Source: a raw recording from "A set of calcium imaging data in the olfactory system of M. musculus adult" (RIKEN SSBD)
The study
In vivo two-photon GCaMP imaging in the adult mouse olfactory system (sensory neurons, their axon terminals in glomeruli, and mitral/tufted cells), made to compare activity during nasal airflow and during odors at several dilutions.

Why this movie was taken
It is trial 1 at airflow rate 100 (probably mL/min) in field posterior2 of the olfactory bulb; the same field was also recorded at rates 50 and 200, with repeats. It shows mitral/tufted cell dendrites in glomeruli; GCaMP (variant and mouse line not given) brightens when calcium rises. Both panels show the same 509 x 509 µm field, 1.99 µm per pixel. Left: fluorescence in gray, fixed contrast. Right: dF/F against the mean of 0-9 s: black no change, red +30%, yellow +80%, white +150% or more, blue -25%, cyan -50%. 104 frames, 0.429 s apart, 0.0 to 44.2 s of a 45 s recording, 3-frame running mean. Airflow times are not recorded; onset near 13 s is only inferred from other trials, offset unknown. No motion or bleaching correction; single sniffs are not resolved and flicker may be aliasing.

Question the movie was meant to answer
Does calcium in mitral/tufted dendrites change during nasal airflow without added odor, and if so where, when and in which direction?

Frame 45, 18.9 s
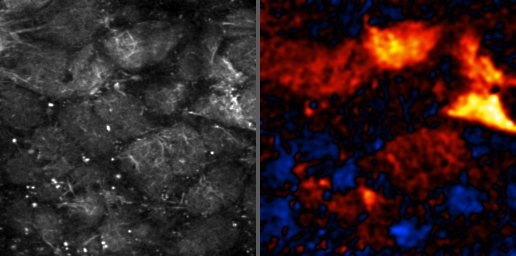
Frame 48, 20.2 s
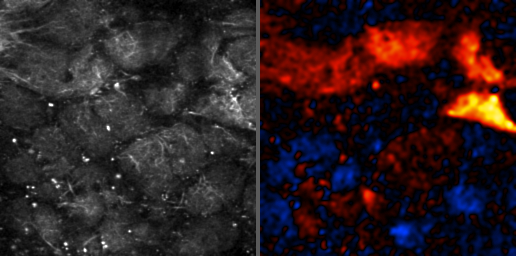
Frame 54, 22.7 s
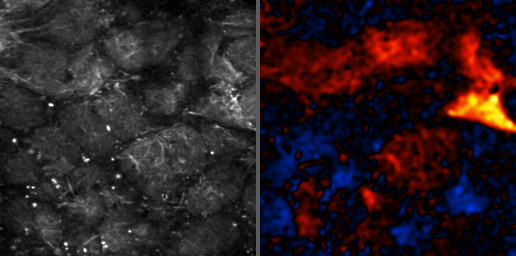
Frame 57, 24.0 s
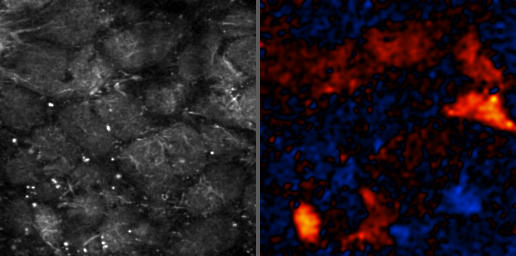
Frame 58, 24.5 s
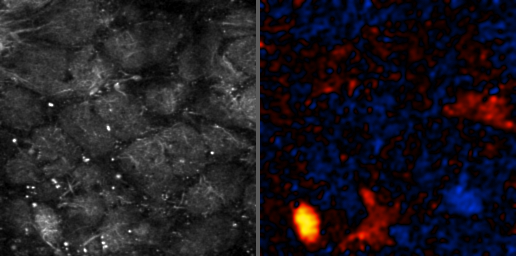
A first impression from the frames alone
One glomerulus reverses sign: depressed at onset, then a near-100% surge as the sustained responders collapse. Frames: this tuft lies below its baseline while its neighbour is strongly driven at 14.6-17 s. It crosses baseline near 18.6 s, reaches about 15% by 21-22 s, jumps after 23.2 s to nearly 100% at 24.9 s, then decays over more than 4 s. The right-edge, upper-middle and central tufts collapse at about the same time. The crossing and slow climb happen 4-5 s before the collapse, so a pure airflow-offset burst does not cover the whole course. Inference: two components may be present, a slow escape from suppression followed by an offset- or pressure-change-driven sensory burst. My summary records the surge in other trials of this field, so it is unlikely to be spontaneous. A glomerulus whose main output signals the end of flow would be a notable mechanosensory code.

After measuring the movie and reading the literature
One glomerulus bursts when nasal airflow apparently stops
In one field of a mouse's smell centre, one small cluster of nerve-cell dendrites dims when odor-free air apparently starts flowing through the nose and surges about ten seconds later, in 6 of 6 recordings; in the five at the two higher flow rates the surge coincides with other clusters switching off, but why it happens is untested.

What could not be tested comes first: valve and pressure times are missing, apparent flow duration never varies, no blank trial or axon recording of this field was available, and rate 50 rests on one trial. Cause is therefore inferred.

What is seen is firm. Most tufts in this field brighten near 13 s, when odor-free airflow apparently starts. One lower-left tuft dims by 9-14% and then, at 23.1-23.6 s, surges to +69 to +107%, in 6 of 6 trials of one field, presumably one animal. In the main trial it crosses baseline at 18.9 s, sits near +11% and peaks at +88%, slightly below the reader's near-100%. In-plane drift, surround contamination and color scaling do not explain it. Nearby puncta dim somewhat during flow, and axial movement was not measurable, but no surge-sized change occurs in them. The three-frame averaging blurs timing by about one frame and could not create a rise lasting seconds.

The surge coincides with collapse of sustained tufts in 5 of 6 trials, all those at rates 100 and 200. At rate 50 those tufts were already silent (drop 0.9%, within noise), so timing there rests on the match to other trials and on a second, weaker tuft that rises within about two frames in 6 of 6. The collapse is not perfectly sharp; some tufts fall earlier. Flow end is the likely trigger, but a fixed delay from onset is possible.

The level before the surge falls with rate: +41% (n=1), +7 to +12% (n=3), -6 to -8% (n=2). This fits suppression graded with flow. Its anticorrelation with the rest of the field is largely a shared trend and disappears after detrending at rate 200, so it does not establish lateral inhibition.

Is the burst merely release from inhibition? At rates 100 and 200 an adjacent tuft does collapse, so release may contribute. At rate 50 nothing within 120 um falls more than 4.7%, and the tuft surges by 62% anyway. This single trial is the main evidence for a second component. Increments are similar, not identical, across rates (gray 112-138%), the peak falls with rate, and the surge is slightly later at 200.

The nearest known result opened is odor OFF responses and inhibited glomeruli in mouse juxtaglomerular cells (PMC3578271). What remains new is such behaviour in a mitral/tufted tuft under airflow without added odor, at three rates. The probable source paper could not be opened and may show it. I call it a new case of a known kind. Varying flow duration with logged pressure, and imaging axons of the same glomerulus, would decide.

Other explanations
(a) Fixed delay from onset: the apparent window is always about 10 s, so not excluded. Against: coincidence with collapse in 5 of 6. 0.12.
(b) Release from lateral inhibition or post-inhibitory rebound as whole cause. For: adjacent tuft collapses at rates 100 and 200; rebound in tufted cells is cited in print. Against: rate 50, with no local collapse and the tuft already excited (n=1). Glomeruli outside the field or plane are not excluded. 0.25.
(c) Chemistry: clean flow strips odorants, or stagnant, warm or re-inhaled air reaches receptors afterwards. For: slow decay. Untested. 0.25 as origin.
(d) Mechanical transient from valve or pressure change. For: abrupt rise and roughly similar increment. Untested. 0.3 as origin.
(e) Sniff bout or arousal: same time in 6 of 6 argues against, but a breathing change linked to flow end is possible. 0.08.
(f) Motion, focus, averaging or display artefact: in-plane tests and agreement of panels argue against; z was not tested. 0.03.
(g) Spontaneous event: nothing above 6.6% before 12 s, timing repeats 6 of 6. Below 0.01.

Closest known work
Nearest, PMC3578271 (opened): mouse bulb juxtaglomerular cells with odor OFF responses, shown by varying pulse duration to follow offset; inhibited glomeruli also seen. Left as new: the same kind of sign-reversing, off-type signal in a mitral/tufted tuft with airflow and no added odor, over three flow rates. Missing here: their duration test.
PMC13116878 (opened): basal glomerular map dependent on airflow, and summary of the likely source; no flow-offset response in passages read.
PMC3027679 (opened): rat M/T units at several nasal flow rates with deodorized air; no flow-offset burst in passages read.
PMC8059884 (opened): suppressive M/T calcium nearly always accompanied by reduced glutamate; favours input-level suppression over lateral inhibition. Odors.
PMC8127944 (opened): cites rebound excitation after inhibition in tufted cells; odor plumes.
PMC5719977 (opened): mitral cells on odor backgrounds; nothing on offset bursts in passages read.

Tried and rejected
- Earlier claim that a residual collapse marks flow end at rate 50: withdrawn. That mask was chosen by the fall itself; an independent mask shows only 0.9%.
- Earlier use of within-trial anticorrelation as support for lateral inhibition: weakened by detrending.
- Earlier 'rate-invariant' burst: narrowed to similar increments.
- In-plane motion, surround contamination and color-scale artefact: rejected.
- Ordering surge before collapse: not resolvable.
- Uniqueness: strongest riser by far at every rate (65-82% in the smoothed map), but a right-edge tuft (24-36%) and weaker patches also rise.
- Pixel correlation of depression with surge (r -0.1 to -0.5): consistent with one structure, not proof.

